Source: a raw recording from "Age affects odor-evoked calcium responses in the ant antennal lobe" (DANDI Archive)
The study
The authors image odour responses in the antennal lobe of living clonal raider ant workers (Ooceraea biroi, clonal line B; ie1-DsRed, ObirOrco-QF2, 15xQUAS-GCaMP6s), about two weeks or two months old, to ask whether odour coding differs with age. Five general odorants and two alarm pheromones were given at 3% or 48% in paraffin oil.

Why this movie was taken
It is one of many trials in the collection, not chosen for what it shows. A 15-day-old ant received 3% 3-hexanone, a general odorant, triggered from 2.4 to 7.4 s. GCaMP6s reports calcium in Orco-positive olfactory sensory axons in the glomeruli. Right lobe; up is lateral, right is anterior. Top row: mean of 4 planes 25-70 µm deep; bottom: mean of 4 planes 85-130 µm deep. Left: fluorescence, contrast fixed per row. Right: dF/F against the first 3 volumes (dark grey no change, brighter a rise, darker a fall), smoothed. Two-photon, 40 volumes 1.21 s apart, 0 to 47.18 s; 0.385 µm per pixel. Only 8 of 33 planes are used, so other glomeruli are missed. Planes were aligned in x and y only: depth shifts can cause flicker or lobe-wide bright and dark mottling, and bleaching can cause slow dimming.

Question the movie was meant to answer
Does calcium in the glomeruli change around the odour stimulus and, if so, where, when and for how long, as distinct from movement or bleaching?

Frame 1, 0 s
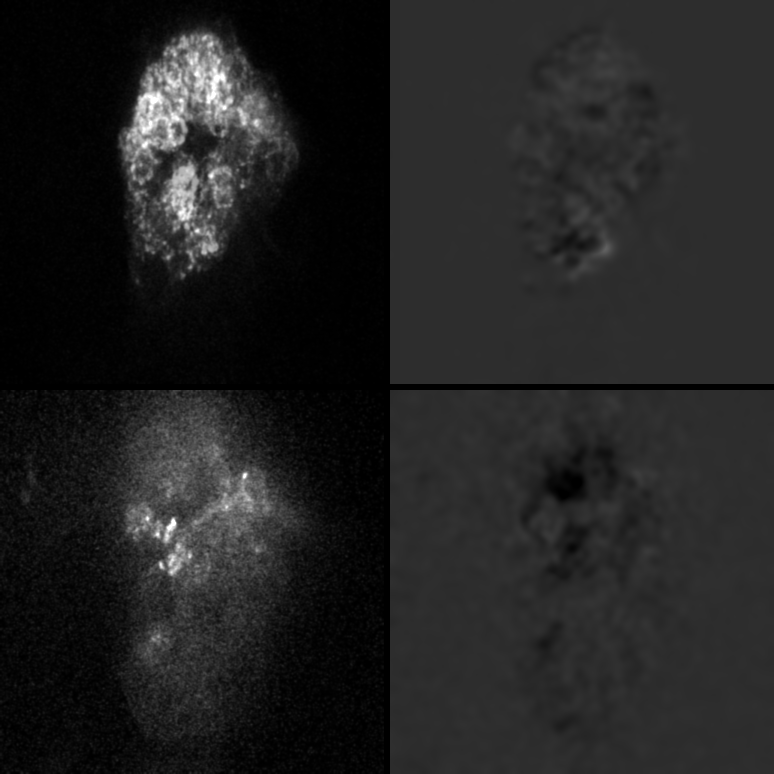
The antennal lobe is the ant's first olfactory relay. Sensory neurons in the antenna send their axons here, and in insects those expressing the same receptor generally converge on one glomerulus, where they excite projection neurons and local interneurons. Clonal raider ants have about 500 glomeruli. Orco, the shared co-receptor, drives GCaMP6s here, so the signal reports calcium in sensory axons, not in their targets. When 3-hexanone opens its receptors, spikes should bring calcium into the terminals of only the glomeruli tuned to it.

No odour has been delivered yet. The axons already carry resting GCaMP6s fluorescence: in the shallow planes their terminals pack the lobe and outline several glomeruli as rings, probably because they concentrate in each glomerular rim. Deeper, a strand, probably an axon bundle, runs among a few bright clusters of terminals.

The shallow glomeruli sit near baseline; the paired dark and bright edge at the medial end suggests a slight shift. One compact deep patch lies clearly below its own baseline. That baseline includes the third volume, at about 2.4 s, so an early odour response may have raised it; spontaneous activity or a depth shift could do the same.

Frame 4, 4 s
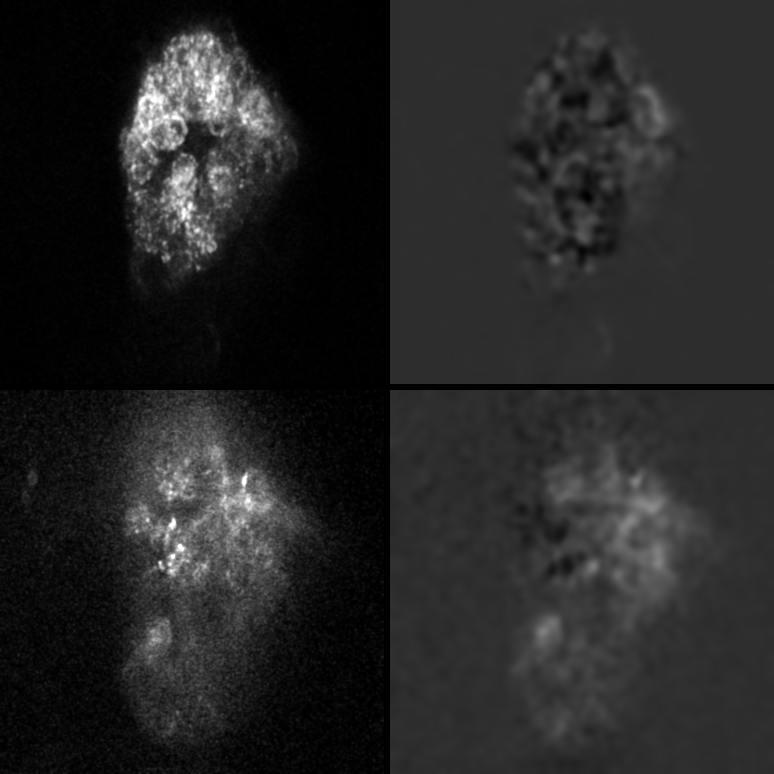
The lobe is probably moving in depth just as the odour arrives, so a calcium response cannot yet be separated from motion. In the shallow planes two neighbouring glomerular rings give way to one larger ring and dark mottling spreads across the lobe. Deeper, glomerular texture appears along the anterior side and signal rises broadly, while the posterior terminal clusters change shape and darken. Axons do not rearrange within seconds, so different tissue has probably entered these planes.

The compact lateral patch is bright by about 2.4 s and stays moderately raised, so the third volume did lift its baseline, but it is a poor candidate for an odour response. It was already climbing at 1.2 s, before the odour, and in another trial from this ant it climbs as early with isopropanol. The lobe settling in depth probably explains it.

The deep anterior terminals, about 40% above their pre-odour level, and a discrete medial glomerulus, visible from the start, brighten only by 4 s, as odour-driven calcium entry would. A shallow anterior rim also rises. A calcium response should survive changes of anatomy and fade slowly after the stimulus ends at 7.4 s; displaced tissue would follow the anatomy.

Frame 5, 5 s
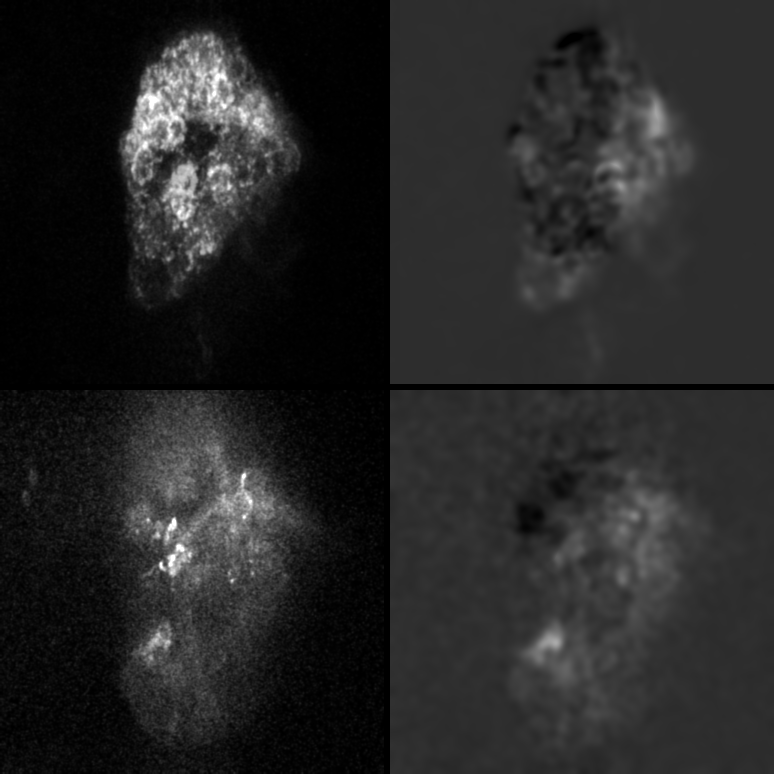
The lobe keeps shifting in depth while the odour is still on, but the deep medial signal now begins to part from the anatomy. In the shallow planes a pale, rimmed glomerulus enters at the medial end and more glomerular outlines appear along the anterior edge, while the lateral tissue darkens. In the deep planes the lateral glomerular texture fades and the axon strand stands out again, much as before the odour. These regional changes fit tissue shifted in depth rather than a wave of inhibition or excitation.

The deep lateral patch falls below baseline as its texture fades, which fits displacement, and terminals posterior to it darken as well.

The medial region behaves differently. Although the deep lateral anatomy has swung back towards its pre-odour appearance, the large medial area is still climbing, about 40% above its pre-odour level, and the discrete glomerulus at its lateral edge brightens further, as calcium entry during odour would predict. That glomerulus has become more lobed, however, so motion may contribute. The deep anterior terminals stay raised, slightly less than at 4 s.

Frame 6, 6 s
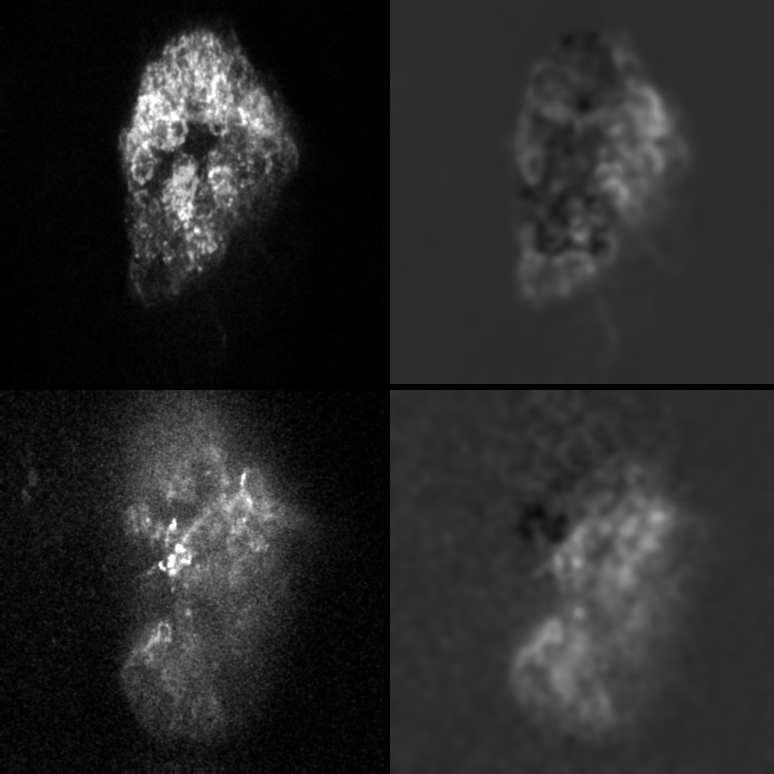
Calcium is probably now entering sensory terminals across the deep anterior and medial lobe, about 4 s after 3-hexanone was triggered. The large medial region climbs to about 80% above its pre-odour level and the deep anterior terminals to about 50%, with a sharp border along the axon strand, while the most lateral deep tissue hardly changes. In a second 3-hexanone trial from this ant the same two regions brighten at 6-7 s, and with isopropanol they rise only weakly. Clearer glomerular outlines within the rise do not by themselves argue for displacement, because terminals filled with calcium also stand out better.

Motion is still mixed in. The medial glomerulus loses its compact bright core and shows a small loop of terminals, although its mean signal is the highest so far. Lateral outlines reappear, and in the shallow planes the lateral darkening eases while the anterior and medial rims stay raised. Movement triggered by the odour could therefore add to the rise.

The deep lateral patch is back near baseline, so it shows no sustained response. The dark spots beside it lie over other, more posterior terminals.

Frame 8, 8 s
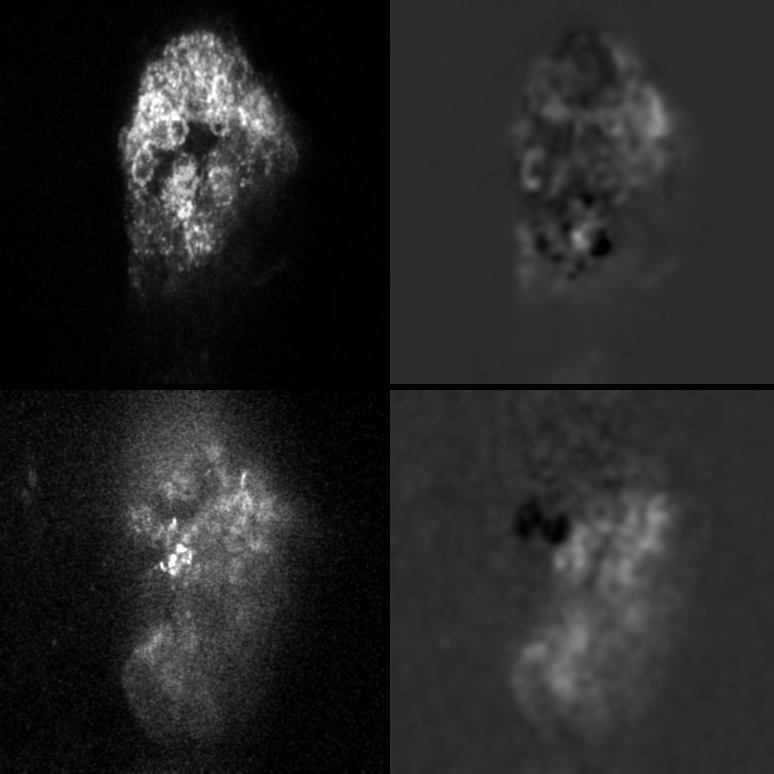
The deep anterior and medial terminals stay bright through odour offset, as slowly clearing GCaMP6s signal would, while the lobe keeps moving in depth around them. The medial region is still about 70% above its pre-odour level by 8 s and the anterior terminals about 40%, each only modestly below the peak at 6-7 s. The medial glomerulus fades more, as its loop of terminals blurs into a diffuse patch; falling calcium could contribute, but the lost outline points to motion.

In the shallow planes the rimmed medial glomerulus that entered during the odour thins and then vanishes, and anterior medial tissue retreats with it. A faint curved process, possibly an axon, appears beyond the anteromedial edge by about 7 s. A posterior glomerular ring sharpens and its dF/F gain traces the rim, as expected from a shifted structure. Raised and lowered spots side by side medially also fit displacement.

Posterior to the lateral patch, two neighbouring clusters of terminals visible since 0 s now form a pair of dark lobes. Paired dips appear in the same place in this ant's isopropanol trial, so they are not specific to 3-hexanone; displacement is likely, though reduced calcium cannot be excluded.

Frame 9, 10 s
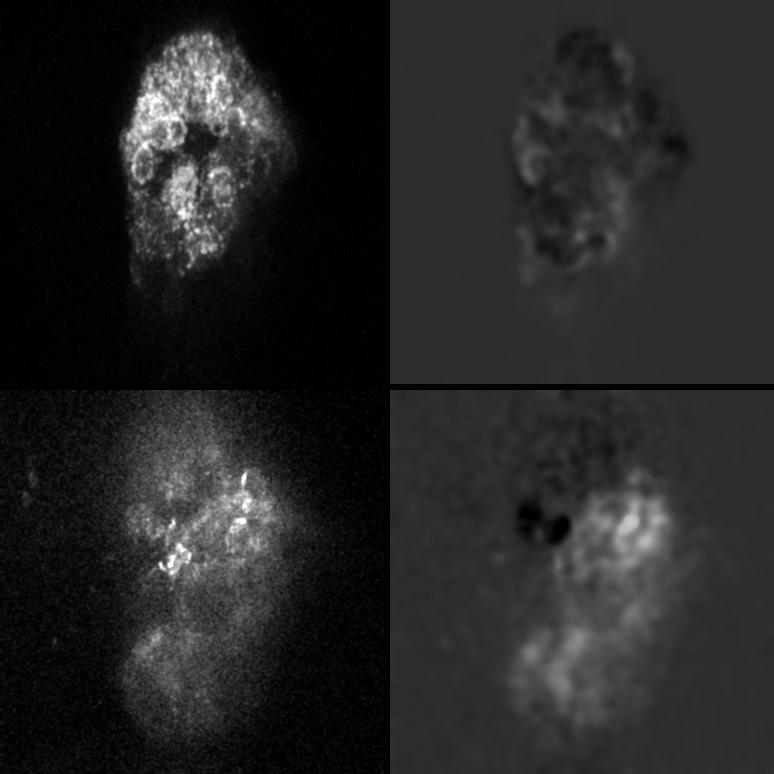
Two to three seconds after 3-hexanone ends, the deep anterior terminals reach their brightest so far, nearly 60% above their pre-odour level, and the medial region holds at about 70%. Growth just after offset does not rule out an odour response: lingering odour, continued firing and slow GCaMP6s could all prolong it, and in another ant given 3-hexanone the same deep crescent keeps brightening until about 10-13 s. The bright terminal clusters and outlines beside the axon strand could be calcium-filled terminals, displaced anatomy or both.

Movement clearly continues in the shallow planes, where the anterior rim drops within one volume from clearly raised to below baseline. Posterior and central glomerular rings become more complete, and the medial bright-dark pair largely flattens. The shallow rise that accompanied the odour was therefore probably mostly displacement.

The paired posterolateral dips keep their two separate, glomerulus-sized outlines while tissue around them is redrawn. Their persistence could reflect a lasting depth offset or lower calcium in those terminals.

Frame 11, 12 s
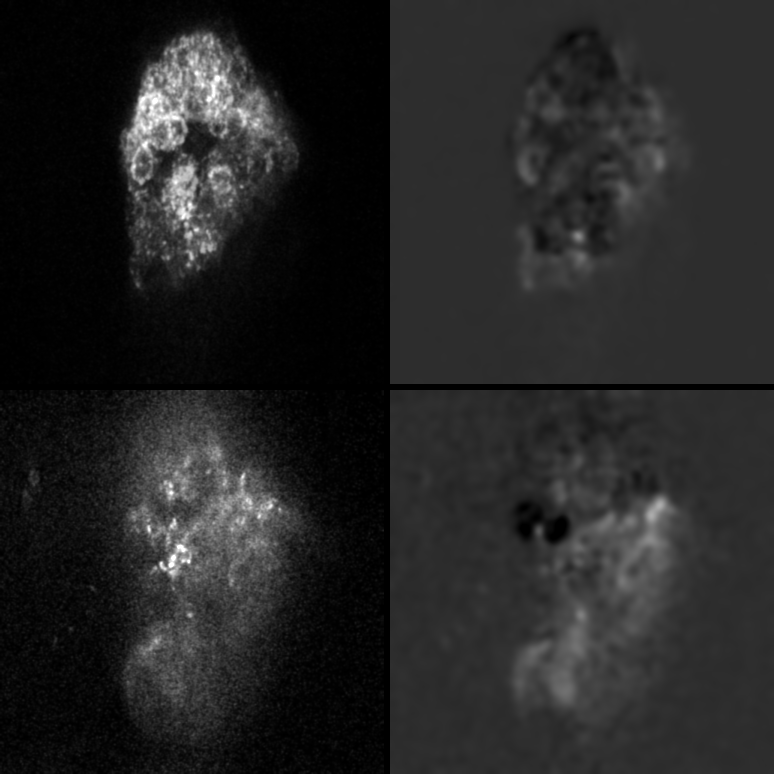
The deep medial terminals keep fading slowly 4-5 s after 3-hexanone ended, as clearing calcium would, while a sharper anterior drop shows that the lobe is still moving. The medial region remains about 60% above its pre-odour level, along its rim and a central band, and has changed little from volume to volume. Such gradual loss through changing anatomy supports an odour response that is outlasting the stimulus.

The deep anterior rise falls in one step, by 11 s, from nearly 60% to below 40%, as its brightest terminal clusters and outlines disappear, and then holds. It has not collapsed: a narrower rise remains along the anterior edge. By 12 s the axon strand has blurred and lateral glomerular texture has reappeared, so displacement probably removed the brightest part. The shallow anterior rim meanwhile swings from below to above baseline as more tissue enters there.

The paired posterolateral dips hardly change while their surroundings are redrawn, so whatever lowered these terminals has not reversed.

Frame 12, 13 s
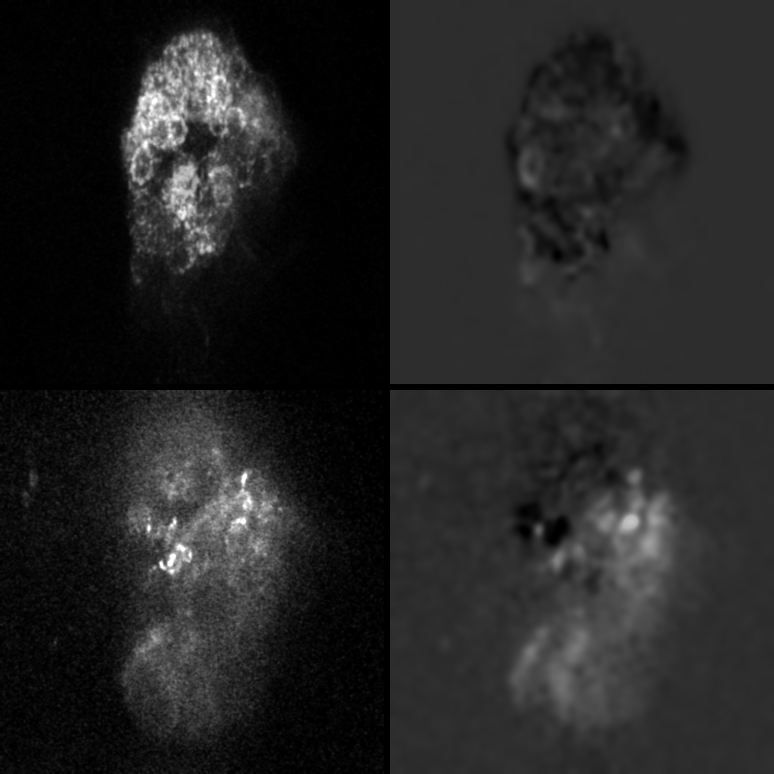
The lobe has probably swung back toward a depth it occupied earlier, lifting the deep anterior signal again on top of a calcium response that is still fading. The axon strand and terminal clusters beside it sharpen, and dF/F brightens there in discrete spots, much as at 10 s, taking the anterior rise back to about 50%. In the same volume the shallow anterior rim drops from above to below baseline, one of its glomerular rings blurs, and the faint curved process last seen beyond the medial edge at 4-6 s returns. The rebound is therefore better explained by displacement than by a second burst of activity, although spontaneous activity could add to individual spots.

The large medial region stays diffusely raised, about 65% above its pre-odour level and only slightly brighter than at 12 s. It follows these swings much less than the anterior spots do, which fits slow clearance of calcium from many terminals better than repeated changes of depth.

The paired posterolateral dips persist but become more ragged, as expected if motion is altering their edges.

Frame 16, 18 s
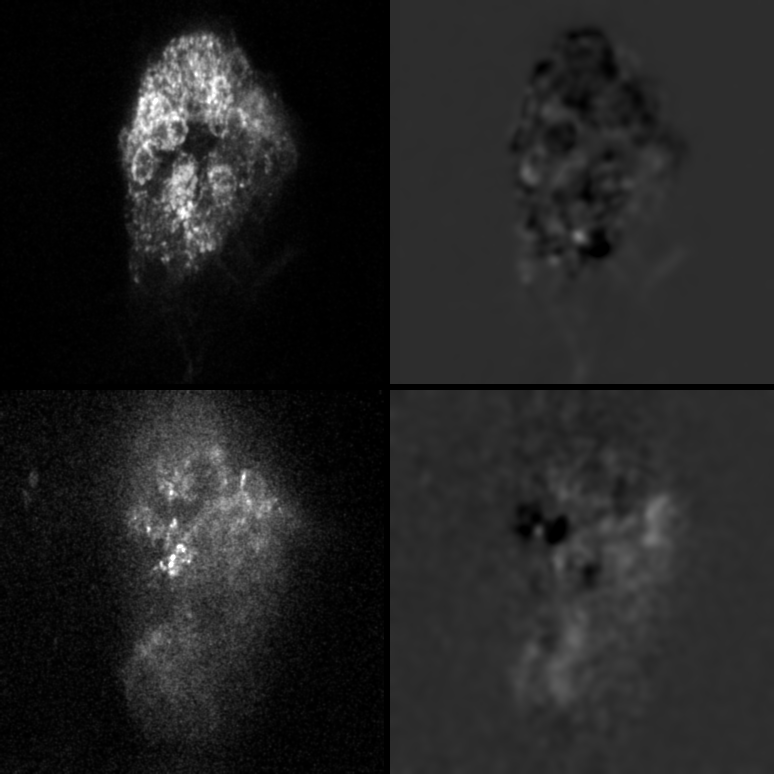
The deep terminals are returning toward baseline, partly through a change of depth and partly, in the medial lobe, with a slower fall that fits calcium clearing after 3-hexanone. The anterior rise is still strong at 15 s, nearly 50% above its pre-odour level, then more than halves by 16 s as the terminal clusters beside the axon strand dim and blur; about 20% remains at 18 s, mostly along the anterior edge. So abrupt a step probably includes displacement.

The large medial region falls from about 55% at 15 s to about 40% at 16 s and 35% at 18 s, so it has lost half its peak only some 8 s after odour offset. That is long for GCaMP6s alone, and would need lingering odour or continued firing as well. A small dip opens where the medial glomerulus had been bright at 16 s and then softens.

In the shallow planes, a faint straight process, possibly an axon bundle, comes into view beyond the anteromedial edge from 16 s, and a paired bright and dark spot forms medially; both fit movement. The paired posterolateral dips hold their position and depth throughout.

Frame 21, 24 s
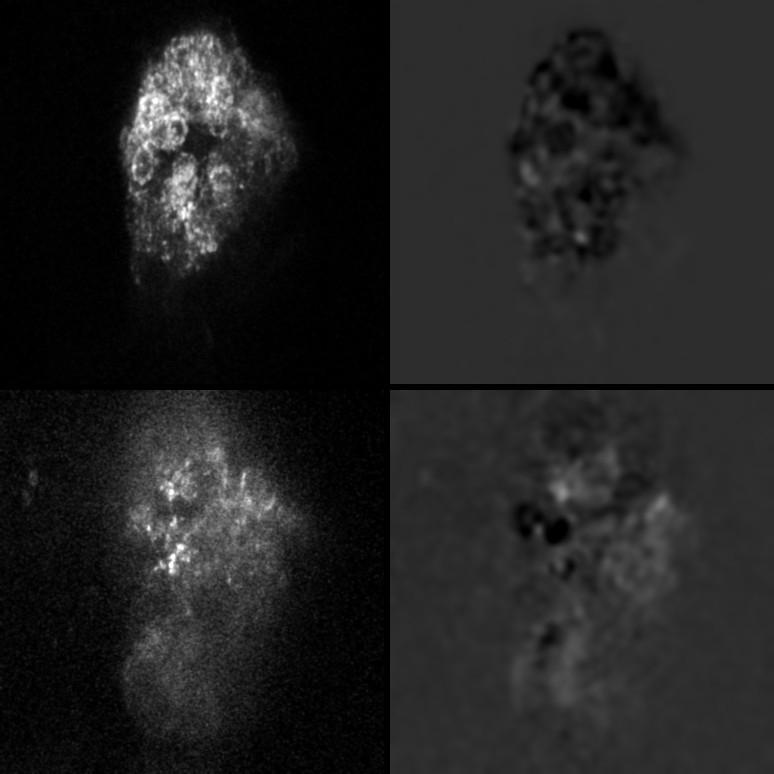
The deep medial axons still carry a weak tail of the raised signal 11-17 s after 3-hexanone ended, while movement goes on over a slow shallow decline. The medial region remains about 30% above its pre-odour level and the anterior terminals about 15%, both nearly level, so the remaining calcium signal is fading slowly or is partly a lasting depth offset. A small dip recurs at the former medial glomerulus.

The shallow axons sink further below baseline across much of the lobe, most clearly laterally and along the anterior side by 23-24 s, while their glomerular rings stay recognisable. Bleaching of GCaMP6s probably contributes, but a brief anterior rise at 19 s and the loss of the straight process beyond the lobe by then show that depth shifts are superimposed. Inhibition of the axon terminals is not needed to explain this.

The deep lateral patch that was low at 0 s is above baseline from 19 s, dips at 23 s and is brighter and better defined at 24 s as the axon strand blurs. Such a late, anatomy-linked rise fits displacement, though spontaneous calcium activity there is possible. The paired posterolateral dips persist.

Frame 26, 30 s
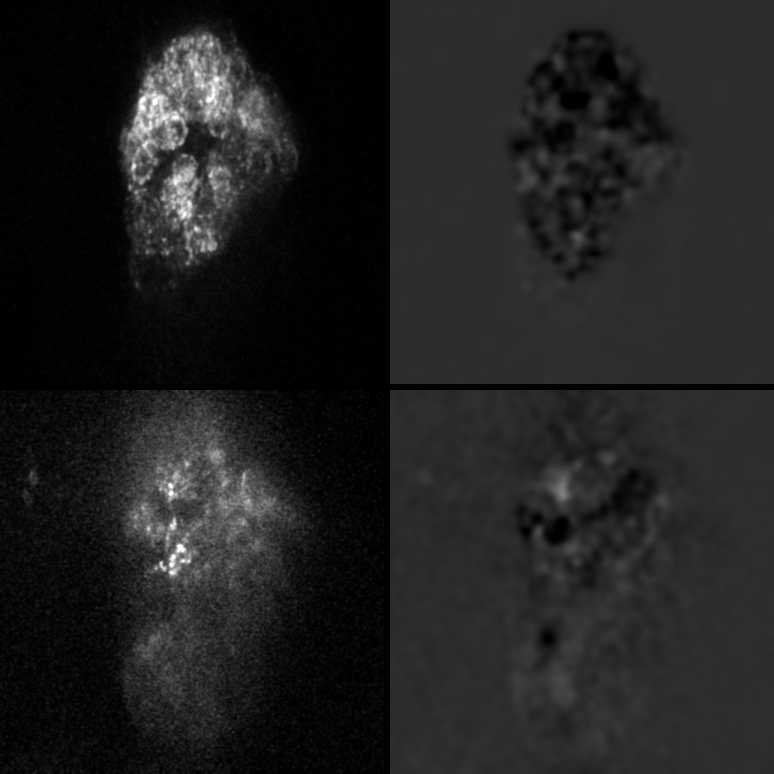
The deep axons have lost most of their raised signal 17-23 s after 3-hexanone ended, as the lobe keeps shifting between depths. The medial region declines from about 20% above its pre-odour level at 25 s to about 10% at 28 s, continuing the slow fall. It then rebounds with the anterior terminals at 29 s and drops again at 30 s, when a dip shows along the axon strand. Calcium clearing from terminals would not reverse like this, so movement explains these brief swings better than new activity. A faint process beyond the shallow medial edge also comes and goes.

The shallow axons stay below baseline, with bleaching probably contributing.

The paired posterolateral dips survive every swing. Their terminals were near baseline at 0 s and through about 2.4 s, so they have not simply returned to a pre-odour level after an early response; a lasting depth offset or lowered calcium remains possible. The lateral patch stays raised, as it has mostly been since 19 s, perhaps through lasting displacement or spontaneous activity.

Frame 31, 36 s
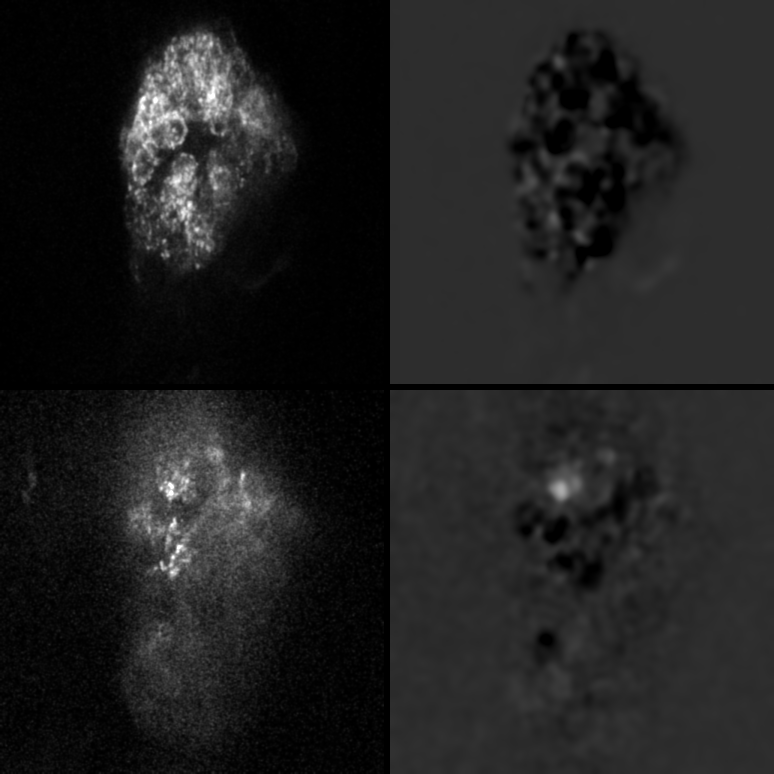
The deep odour-linked rise has run its course 23-29 s after 3-hexanone ended, and what remains is mostly movement. By 34 s the medial region and the anterior terminals are close to their pre-odour level. At 35 s they rise together, by about 25% and 20%, then fall back within one volume. That loss is abrupt for GCaMP6s decay across so many terminals, so a brief depth shift is likelier than a burst of activity.

The lateral patch, mostly raised since 19 s, behaves partly on its own: it weakens at 33 s, then becomes compact and stays bright at 36 s after the anterior rise has gone. Spontaneous calcium entry is possible, but the posterior clusters thin and new dips form beside them, so shifted anatomy could explain both.

The paired posterolateral dips persist, as does the small medial dip, softened only at 35 s. Shallow axons sink further, probably through bleaching plus displacement, as a curved process comes and goes beyond the anteromedial edge.

